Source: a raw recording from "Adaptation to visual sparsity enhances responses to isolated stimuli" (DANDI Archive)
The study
The authors image genetically targeted neurons of the motion-vision pathways in the optic lobe of living, head-fixed Drosophila by two-photon microscopy while the fly views light and dark patterns. They ask whether and how these neurons adapt to stimulus sparsity, that is, whether contrast changes are rare and isolated or dense.

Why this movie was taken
It is one of many recordings across cell types and flies, not chosen for what it shows; it may be uneventful. Mi1 neurons (ON-pathway medulla cells) of a 2-7-day-old female (+;+;R19F01_iGluSnFR) express iGluSnFR, brighter when more glutamate reaches the cells. One optic-lobe plane. Top: fluorescence. Bottom: difference from each pixel's median in this clip (grey none, white brighter, black dimmer), more heavily smoothed. First minute of a 15-min recording, 0 to 59.62 s, 156 frames, each averaging 5 raw frames (about 0.38 s, from the stated 13 frames/s; the file also carries a conflicting rate of 3). Background subtracted; bleaching uncorrected, and no motion correction beyond the authors' own. Speckle is photon noise; paired black and white edges may be tissue motion; faint stripes may be stray stimulus light. Stimulus identity and times, scale and orientation are not recorded.

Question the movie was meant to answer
Does the glutamate signal at Mi1 cells change during visual stimulation, and if so where, when and in which direction?

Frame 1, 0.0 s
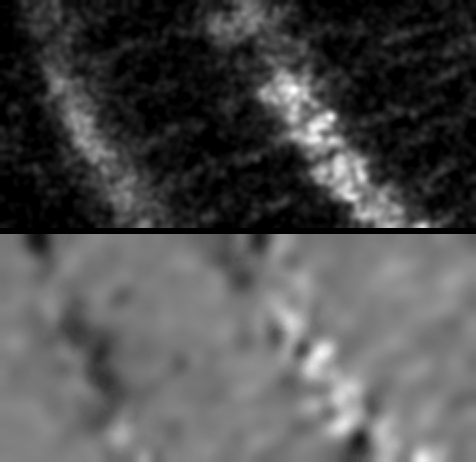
Mi1 neurons repeat once per column across the medulla, relaying the ON (brightness-increase) signal to motion-detecting T4 cells. Each sends a thin neurite through the neuropil and branches in layers M1, M5 and M9/10, so neighbouring arbors merge into bands. Two bands are visible: a bright one broken into patches, perhaps columnar arbors, and a dimmer, smoother one. Their layers cannot be assigned without orientation. Faint oblique streaks between them may be connecting neurites, though stray stimulus light could look similar.

Known work makes L1 a main glutamate source. L1 depolarizes when light dims and releases glutamate, which inhibits Mi1 through GluClα chloride channels. Brightening cuts that release and frees Mi1 to depolarize. In L1-recipient layers, iGluSnFR should therefore rise with dimming and fall with brightening; it reports input, not Mi1's own voltage. The experiment probes whether this input depends on how sparse contrast changes are.

At this moment glutamate signal appears uneven: much of the bright band sits above its clip median, while part of the dimmer band, mainly one flank, sits below. This could reflect layer-specific release, but dark edges beside bright patches suggest some tissue displacement, and unbleached indicator could raise early values. One frame cannot show a stimulus response.

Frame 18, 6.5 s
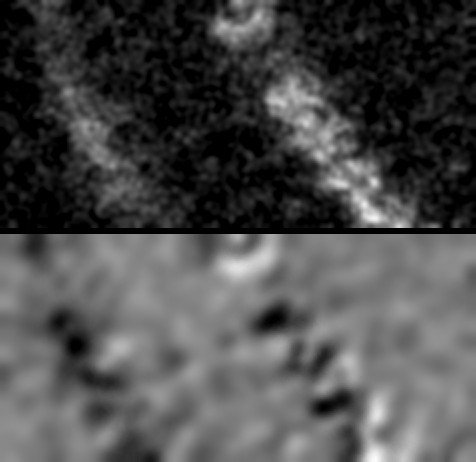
Glutamate at the dimmer layer of Mi1 arbors falls sharply twice, probably because the screen brightens and an OFF-type input such as L1 cuts its release. Before that, iGluSnFR in the bright layer peaks at 1.2 s, about 17% above its median, and the dimmer layer rises by about 11%; both then ease, which bleaching alone would not produce. The cause of that early rise is unknown.

At 4.2 and 4.6 s the dimmer layer drops by 25 to 29% along most of its length, while the bright layer stays near its median. The arbors have barely moved, and the layer is back by 5.0 s. The background is grainier during exactly this drop, as photon noise from stray screen light would make it. That grain also hides the faint neurites, so their fading need not mean defocus.

A second burst of grain starts at 6.2 s, and the dimmer layer again falls by about 26%. By 6.5 s the brain has really shifted: both layers are displaced, their texture changes and one arbor patch becomes a ring. The local edges are therefore not interpretable, but the loss began before the largest shift.

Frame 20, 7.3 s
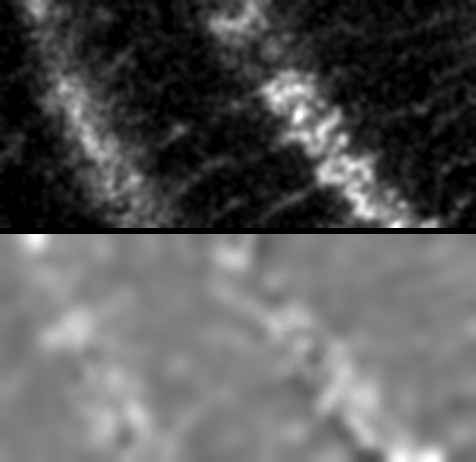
Glutamate input to the Mi1 arbors jumps up as the second burst of stray light ends, as expected if OFF-type terminals release when the screen darkens. The brain settles first: by 6.9 s the arbors are close to register again, yet the dimmer layer is still about 12% below its median and the background still grainy. Only at 7.3 s, when the grain disappears, does the dimmer layer's iGluSnFR signal rise to about 16% above its median, along nearly its whole length. The bright layer rises by about 9%.

The order matters, because realignment precedes the rise and so cannot be its main cause. The rise is broad and lacks the paired dark edges seen at 6.5 s. Release by L1 on dimming would explain it; in Drosophila, iGluSnFR on Mi1 in layers M1 and M5 rises when light goes off and falls when it comes on [PMC6845231].

The thin processes between the layers also become clear, mainly because the obscuring grain has gone. They curve, and one runs up to an arbor patch in the bright layer, which favours Mi1 neurites over stray light.

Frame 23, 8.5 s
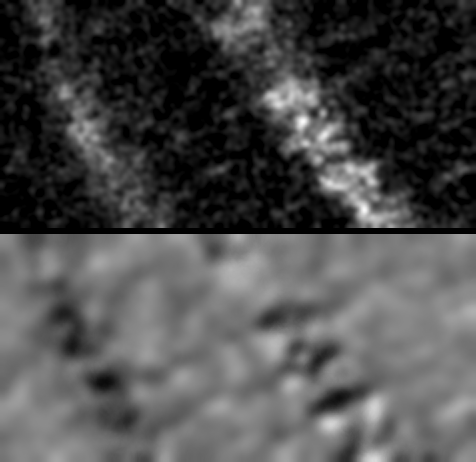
The dimmer layer of Mi1 arbors loses iGluSnFR signal again, most likely because a third brightening of the screen cuts OFF-type glutamate release. The rise at 7.3 s is brief: the layer is back near its median by 7.7 s while the background is still quiet, so release seems to fade within about 0.4 s of its onset. At 8.1 s the grain returns and the layer darkens along much of its length, by about 17%, with little matching bright edge and little tissue movement. The bright layer stays near its median, so a uniform loss of light is excluded.

This is the third time that grain and loss have come together, after 4.2 and 6.2 s, about two seconds apart. A regular light pulse acting through L1 is the simplest reading. The linking neurites fade because noise hides them.

By 8.5 s both layers have been displaced, mainly along the band, so the bright layer's paired edges there are movement. The dimmer layer's loss deepens slightly to about 23%, but it had begun before this shift.

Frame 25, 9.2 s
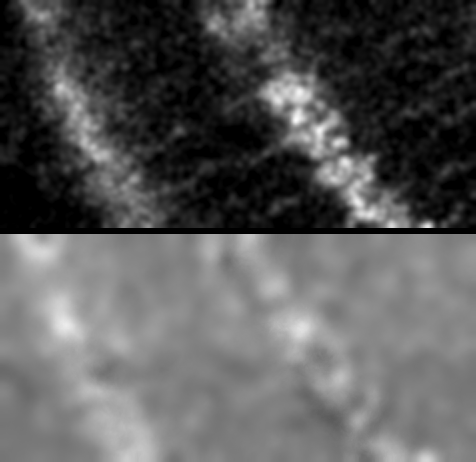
Glutamate input to the dimmer layer of Mi1 arbors surges as the third light pulse ends. At 8.8 s the background is still grainy and the layer is about 18% below its median; one frame later, at 9.2 s, the grain has gone and the layer is about 21% above it, along its whole length. The bright layer rises too, by about 8%. iGluSnFR is fast enough for such a step.

This repeats 7.3 s, so the layer now cycles between low during the grain and high just after it. In other flies from this study the grain bursts come at the same times, which fits a shared screen stimulus rather than chance movement of one brain. Mi1 calcium in another fly rises during the bursts, confirming that they are bright phases. Glutamate that falls in light and rises in darkness has the sign expected of L1 terminals, and that fall would release Mi1 from inhibition.

The tissue also returns to register between these frames, but a sideways shift of this size would barely change the layer's total signal.

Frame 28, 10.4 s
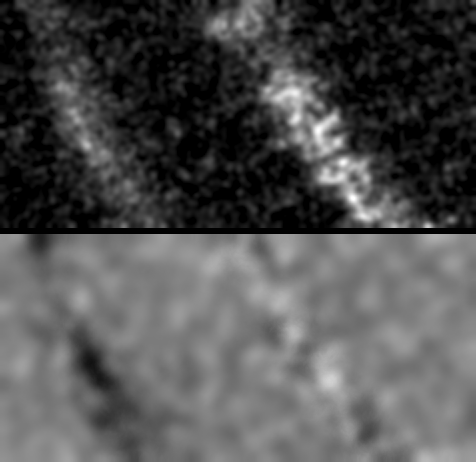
Glutamate reaching the dimmer layer of Mi1 arbors falls during a fourth light pulse, and this time the brain is almost still. After the 9.2 s surge the layer is near its median at 9.6 and 10.0 s, so the burst of release on darkening lasts only about one frame. At 10.4 s it drops about 21% below its median along much of its length, with no comparable bright flank. The bright layer stays slightly above its median and keeps its arbor pattern.

The background becomes partly grainy at 10.0 s and fully so at 10.4 s, as at 4.2, 6.2 and 8.1 s, so the loss again goes with brightening. With the arbors displaced by less than a pixel, movement is a poor explanation, and a uniform loss of light or indicator is excluded by the steady bright layer.

Reduced release from an OFF-type glutamatergic neuron fits: L1, or Mi9 if this layer is M9/10. Earlier work found only weak Mi1 iGluSnFR signals in M9/10, rising to both light on and off, so this polarity points more toward an L1-recipient layer [PMC6845231]. The two layers evidently receive different glutamate signals.

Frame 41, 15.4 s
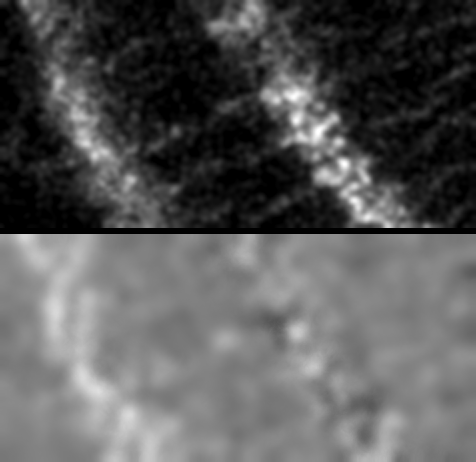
Glutamate input to the dimmer layer of Mi1 arbors keeps following the light pulses, falling in each bright phase and rebounding when it ends. The layer is still about 21% low at 10.8 s and recovers to 8% above its median by 11.2 s. It then falls again by 21 to 26% at 12.3 and 12.7 s, rebounds to 15% above at 13.5 s, falls by about 22% through 15.0 s and rises to about 23% above at 15.4 s.

The background is grainy at 12.3 to 13.1 s and again at 14.2 to 15.0 s, and quiet between. The pulses therefore recur about every 2 s, each lasting about 1 s. The arbors move little, so the regular swings are hard to explain by focus. OFF-type release suppressed by light and boosted by darkness explains both directions.

The bright layer follows weakly, dipping by up to 8% at 15.0 s and gaining about 4% at 15.4 s. The linking neurites vanish and reappear with the grain, because noise hides them. The rebound is as strong now as at 9.2 s, so this response shows no obvious fading over the cycles.

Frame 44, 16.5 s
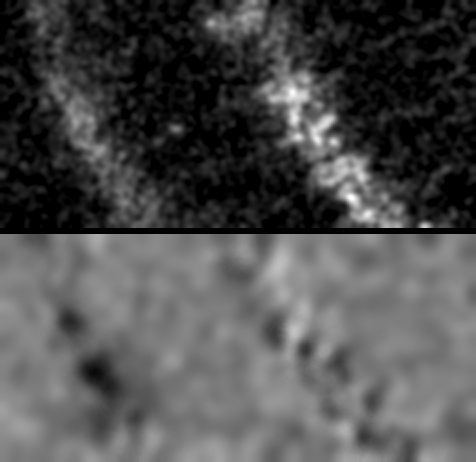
Glutamate input to the dimmer layer of Mi1 arbors falls again, in two steps with different causes. First the burst that follows darkening fades: by 15.8 s iGluSnFR has dropped from about 23% to 7% above its median while the background is still quiet. Then the next light pulse begins. At 16.2 s the grain is partly back and the layer is slightly below its median; at 16.5 s the grain is full and the layer is about 18% low. The frame at 16.2 s probably spans the start of the pulse, so loss and brightening coincide within the time resolution.

This gives the response a shape: a transient release on darkening, then active suppression by light. L1 carries both signals, depolarizing at light off and hyperpolarizing at light on.

The deepest losses are patches along the layer's core without matching bright flanks. They could mark columns losing more input, or simply places with more sensor. The bright layer dips by only about 3%, with paired edges at 15.8 s showing slight movement.

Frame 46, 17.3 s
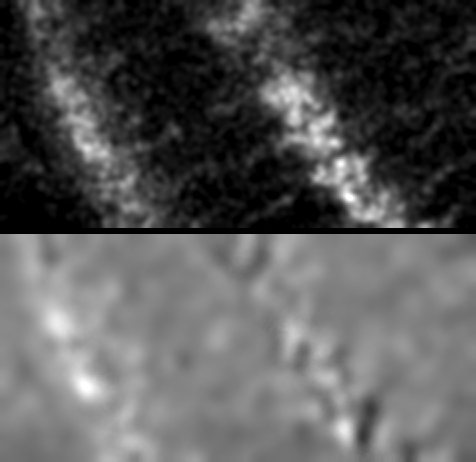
Glutamate input to the dimmer layer of Mi1 arbors jumps back up as another light pulse ends, the seventh in the series. The average loss is deepest at 16.5 s and slightly smaller at 16.9 s, although one core patch is darkest then. At 17.3 s the grain disappears and the layer rises to about 18% above its median, along its full length. The arbors do not move appreciably between these frames, so the step is not caused by realignment.

Seven bright phases since 4.2 s have each lowered this layer by roughly 18 to 28%, and each ending has brought it back up, usually past its median. The bright layer's change is much smaller, about 4% between light and dark. Release from an OFF-type neuron such as L1 explains the direction, speed and repetition.

The gains lie close to the core patches that lost most at 16.5 s, so the same arbors swing both ways, either as the most responsive columns or because sensor is densest there. The rebounds vary between cycles but do not decline steadily, so no adaptation is evident.

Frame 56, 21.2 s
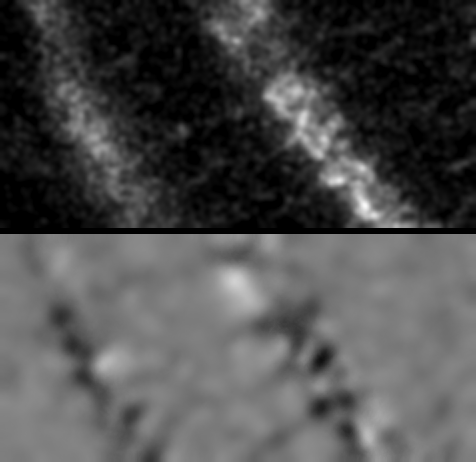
Glutamate input to the dimmer Mi1 layer stops its large two-second swings once the light pulses end. Its iGluSnFR signal is back near its median by 17.7 to 18.1 s, so the 17.3 s burst was brief, and no further bursts of background grain follow. The screen has probably gone to a steady level.

At 18.5 s both layers rise: the bright one by about 10%, in several arbor patches, and the dimmer one by about 8%, mostly toward one end. The bright layer then declines slowly while the dimmer one is nearly flat, so the layers differ in size and duration rather than direction. A slow change in glutamate after the pulses could produce this, but a small focus change could too, since flanking dark spots mark some displacement.

From about 20 s the tissue slides gradually, and signal falls in both layers at 20.4 s. By 21.2 s movement dominates. The neurites fade although the background is quiet, so here their loss is real and means they have left the plane, and arbor patches become thin loops. The 15% drop in the dimmer layer at that moment cannot be credited to glutamate.

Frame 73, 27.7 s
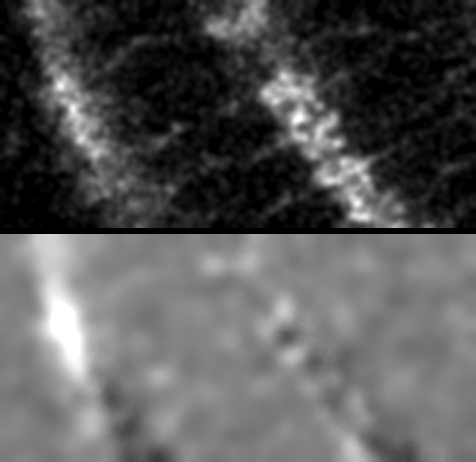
A strong burst of glutamate reaches one half of the dimmer Mi1 layer at 27.7 s, after several quiet seconds. The arbors return to their usual pattern by 23.5 s, and through 26.2 s iGluSnFR in both layers stays within about 5% of its median. A modest rise of about 10% follows in the dimmer layer at 26.5 and 26.9 s.

At 27.3 s the dimmer layer falls by about 16%, most in its middle and far parts. One frame later the half nearest one end has risen 50 to 60% above its median, the middle by about 20%, while the opposite end is still about 16% low. Loss and gain thus occupy different columns at the same moment. Neither layer has shifted by as much as a pixel, and the bright arbors keep their texture, so sliding or defocus is unlikely.

Unlike the earlier pulses, which changed the whole layer together, this is a local response. Because medulla columns map visual space, a moving pattern that brightens and then darkens one part of the view would suppress and then release OFF-type glutamate in the corresponding columns first. The pattern itself is not recorded, so this remains an inference.

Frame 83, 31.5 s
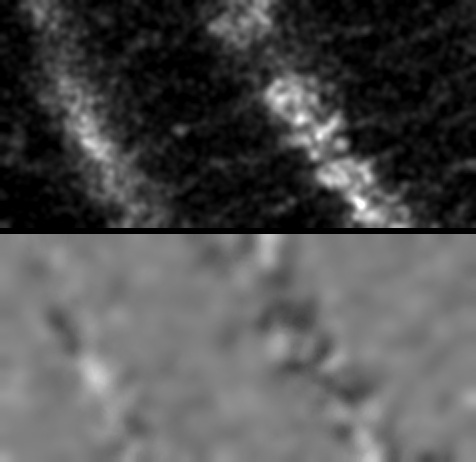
The glutamate burst sweeps along the dimmer Mi1 layer to its opposite end and is then over. At 28.1 s the half that was brightest at 27.7 s is back at or slightly below its median, while the far end, which had been low, jumps about 41% above it. Loss followed by gain has therefore passed from column to column along the layer in under a second. A dark edge moving across the fly's view, releasing OFF-type glutamate in successive columns, would produce this; tissue sliding would not, since the arbors stay in place.

The bright layer carries a weaker, later version. It gains first at the same end at 28.1 s while its other parts dip, then along its whole length by about 9% at 28.5 s. Columns cross the picture obliquely, so some of this lag may come from comparing different columns.

From 28.8 to 30.0 s the dimmer layer stays about 8 to 12% above its median, a smaller, more lasting rise. By 31.5 s it is back near its median. The bright layer is then about 5% low, with slight displacement, so glutamate loss and small movement are not separable there.

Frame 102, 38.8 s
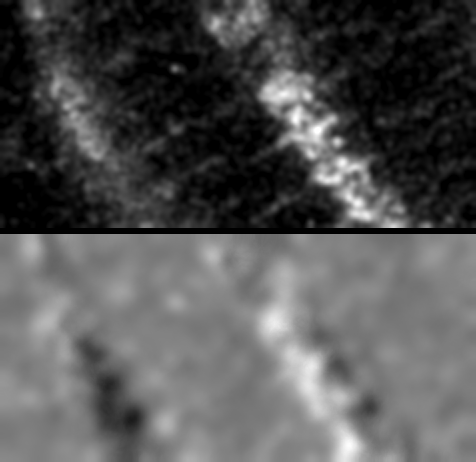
Glutamate input to the dimmer Mi1 layer falls for more than a second before 38.8 s, probably because a bright pattern covers the columns it serves. Until then changes are small: the bright layer stays a few percent low from 31.5 s to about 35 s, then rises to about 4 to 6% above its median at 36.2 to 37.3 s, while the dimmer layer stays within about 6%.

At 37.7 s the dimmer layer drops by about 14%, and at 38.1 s by about 21%, along its length and without an equal bright flank. By 38.8 s its near end, the one that led at 27.7 s, has recovered, but the opposite end is still about 25% low. The background becomes slightly grainier at 38.8 s, as more screen light would make it.

The bright layer behaves differently. At 38.5 s it loses signal in part and gains at the far end, and at 38.8 s it gains about 8% over most of its length. The arbors shift sideways by about one pixel then, which explains some of its paired edges, but they keep their texture and the gain survives allowance for that shift. Different timing of glutamate in the two layers is therefore likely.

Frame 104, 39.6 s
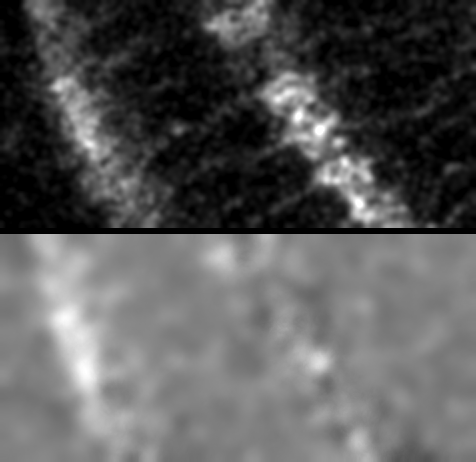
A second glutamate wave runs along the dimmer layer of Mi1 arbors, this time in the opposite direction to the one at 27.7 s. At 39.2 s the end that lost most at 38.8 s jumps about 39% above its median, while the middle and the other end are still slightly low. At 39.6 s the rise has reached the rest: the middle is about 30% up and the near end 35 to 49% up, and the first end is already fading.

As before, each column passes from suppression to release. A dark edge crossing the view the other way would do this through an OFF-type input such as L1. The bright arbors hold their position and texture, so the change is not a tilt of the tissue, and the gain has no equal dark flank.

A beaded neurite linking the layers brightens at 39.2 s together with the columns it joins and is dimmer by 39.6 s. It may be sensing the same passing glutamate, though a small depth change could contribute. The bright layer is only about 4 to 6% up, so the wave is again far stronger in the dimmer layer.

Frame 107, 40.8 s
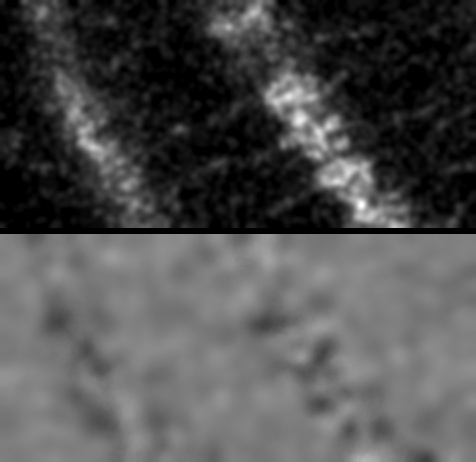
The glutamate wave leaves the dimmer layer of Mi1 arbors at the end where the previous wave entered. At 40.0 s only that end is still raised, by about 20 to 30%, while the rest of the layer has dropped slightly below its median. By 40.4 s this last stretch has settled too. The gain moved along the layer within about a second, and each stretch held it for only one or two frames, which suggests a brief burst of OFF-type release per column rather than lasting drive.

Patchy losses remain along the core at 40.8 s, averaging about 9%, and the bright layer is about 4% low with scattered small changes. Its arbors keep their pattern throughout, and displacement is below one pixel. The end of the wave is therefore not explained by the brain settling.

A fall just after a burst could reflect recovery of the terminals or a return to background light; the movie cannot tell these apart. Bleaching is far too slow for it.

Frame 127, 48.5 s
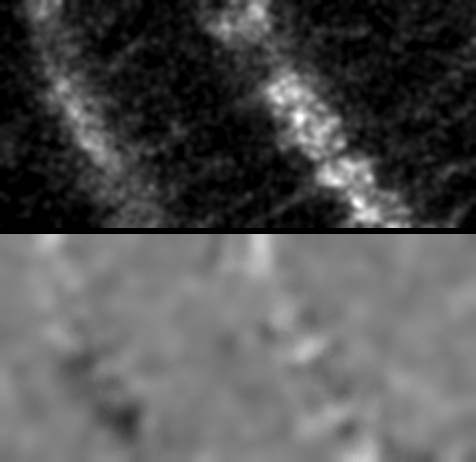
A third wave of glutamate change crosses the dimmer layer of Mi1 arbors, with loss followed by a strong gain. The layer is 5 to 10% above its median at 43.5 and 44.6 s and a little below it at 45.8 s. At 46.9 s the far half falls by about 30%, and at 47.3 s the deepest loss, about 34%, lies in the middle while the far end has already recovered. So the suppression itself moves along the layer.

The gain follows the same way. At 47.7 s the middle and far end rise 15 to 32%, and at 48.1 s the near end rises about 55% while the rest is back slightly below its median. This is the direction seen at 39.2 to 40.0 s. By 48.5 s only a small rise at that end and modest losses elsewhere remain.

A bright feature followed by a dark edge moving over the view would first cut and then boost OFF-type release in neighbouring columns. The bright layer changes by only a few percent overall, mainly gaining at the near end at 47.7 to 48.5 s. Displacement is about a pixel or less and its texture is kept, so a tilt or depth shift is not needed.

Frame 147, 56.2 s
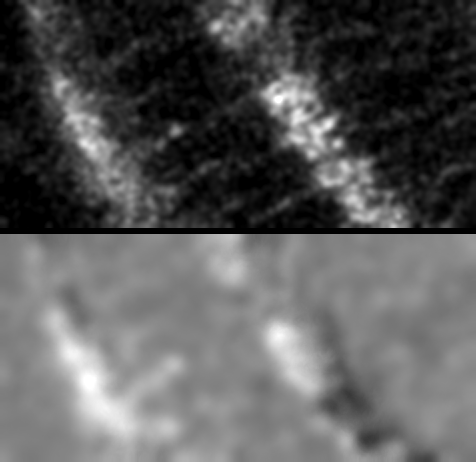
Glutamate input to the dimmer layer of Mi1 arbors undergoes a long suppression and then a fourth travelling burst. The layer is slightly raised at 49.6 s and about 14% up at 50.8 s, then near its median. From 53.1 s it falls steadily, to about 24% below its median at 54.6 s, and stays low along its length until 55.4 s. This is the longest loss so far, about 2.5 s, and it has no bright flank; the bright layer dips by up to 9% with it. A bright pattern standing over these columns and silencing OFF-type release would fit.

At 55.8 s the near end suddenly rises 60 to 70% while the far half is still 13 to 30% low. At 56.2 s the gain has moved on: the far half is 27 to 38% up and the near end only about 10%. The direction is that of the 27.7 s wave and the reverse of the two since.

The bright layer again shows a small, later version, with losses at 55.8 s and a gain in its near half at 56.2 s. A linking neurite brightens beside the active stretch. Arbor positions change by less than a pixel, so denser arbors entering the plane would not explain the ordered sweep.

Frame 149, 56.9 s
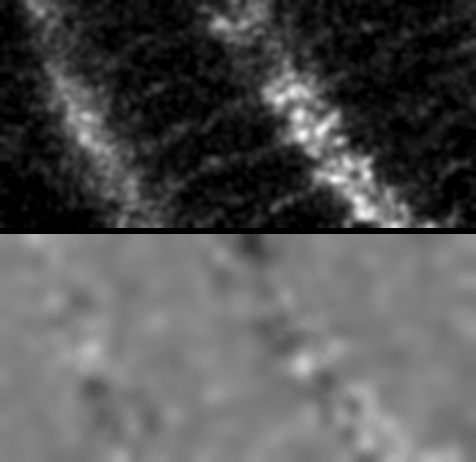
The fourth glutamate wave ends, and the dimmer layer of Mi1 arbors returns to its median within one frame. Its iGluSnFR signal falls from about 23% above at 56.2 s to 3% at 56.5 s and 1% at 56.9 s. Release at each stretch has again lasted only a frame or two, as in the earlier waves, so the response on darkening is transient even after the long suppression that came before it.

The bright layer's gain and loss give way to small mixed changes in the same step, and the neurite beside the dimmer layer loses its extra brightness, as it would if it had been sensing the same glutamate. The tissue shifts by only about a pixel, and the bright arbors kept their texture through the wave, so settling of the brain is a minor contributor.

By 56.9 s the dimmer layer has small neighbouring gains and losses, as does the bright one, with no consistent direction. A curved neurite linking the layers is clear, so the near-median signal reflects a quiet input rather than arbors out of focus.

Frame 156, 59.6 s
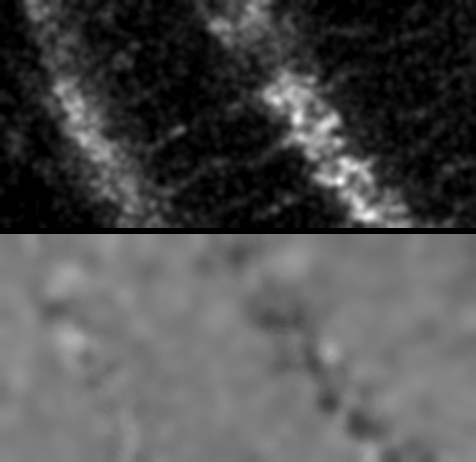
Glutamate input to the bright layer of Mi1 arbors may be slightly lower over these last seconds, while the dimmer layer shows no matching fall. From 57.3 s, patches of the bright layer sit below their iGluSnFR median. The losses are most extensive at 58.8 and 59.2 s, about 7 to 9% on average, and remain scattered along the layer at 59.6 s, with few equal gains beside them. The dimmer layer is raised by a few percent along its core from 57.7 to 58.5 s, then returns to mixed changes.

Different inputs to the two layers could produce this split, as could a slight tilt. Bleaching could also lower late values, most visibly where the sensor is brightest, but it would not explain the patches' shifting from frame to frame. Those shifts suggest small arbor movements.

Across the minute, the dimmer layer gives the clearest glutamate signals. It falls in each of seven light pulses between 4 and 17 s and rebounds as each ends, and it carries four waves of loss and gain after 27 s that cross neighbouring columns in order. Both fit OFF-type release such as L1's. The bright layer follows only weakly.

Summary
Mi1 neurons repeat in each medulla column and carry brightness-increase signals to T4 cells. From other work, L1 releases glutamate when light dims and inhibits Mi1 through GluClα, so iGluSnFR here reports input rather than Mi1's own response. Two arbor layers are visible, one bright and patchy, one dimmer and smoother, joined by thin neurites; the layers cannot be named with certainty without orientation.

Between 4.2 and 17.3 s the background turns grainy seven times, about every 2 s for about 1 s, as stray light from a flashing screen would make it. Each time the dimmer layer's signal falls by roughly 18 to 28%, and it recovers when the grain ends, usually above its median (16% at 7.3 s, 21% at 9.2 s, 23% at 15.4 s). The bright layer changes by only about 4%. After 27 s four waves of loss and then gain cross the dimmer layer, at 27.3–28.1, 37.7–40.0, 46.9–48.1 and 53.1–56.2 s. The gain passes along the layer in about a second, in one direction in the first and last waves and the reverse in the other two. The brain clearly moves near 6.5, 8.5 and 21.2 s, but not enough to explain these changes.

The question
Yes. The glutamate signal changes during stimulation, mainly in the dimmer layer: down when the screen brightens and up, briefly, when it darkens. The drop at 10.4 s is the cleanest example: the layer loses about 21% while the arbors stay still and the bright layer holds. The steps up at 9.2, 15.4 and 17.3 s show the opposite sign. Stimulus times are not in the file, but the grain marks the pulses, other flies in the study show the same pulse times and similar waves, and Mi1 calcium in another fly rises during the pulses. The later local waves, as at 27.7, 39.6 and 56.2 s, fit light and dark edges moving across neighbouring columns, although the pattern is inferred. The seven rebounds vary without steady decline, so no adaptation to repeated flashes is evident; effects of stimulus sparsity cannot be judged from this minute.

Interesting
1. The dimmer layer responds about six times more strongly than the bright one to the flashes. Earlier work found Mi1 glutamate signals falling with light and rising with darkness in M1 and M5, but weak and rising to both in M9/10 [PMC6845231]. The dimmer layer may therefore be an L1-recipient layer, with low to moderate confidence, since Mi9 could supply an OFF signal in M9/10. Mark the layers with a second label, and silence L1 or Mi9 in turn.

2. Release on darkening is brief, lasting a frame or two per stretch, while suppression can last for seconds, as at 53–55 s. L1 terminals may combine a transient OFF burst with a sustained drop in light. Confidence is moderate, because each frame averages 0.38 s. Image faster with flashes of several durations.

3. The waves reverse direction between sweeps, so the layer seems to map stimulus position column by column. Confidence is fairly high for the waves and moderate for the cause. Record the stimulus with a photodiode, present single moving edges of known direction, and compare wave timing with each column's receptive field.

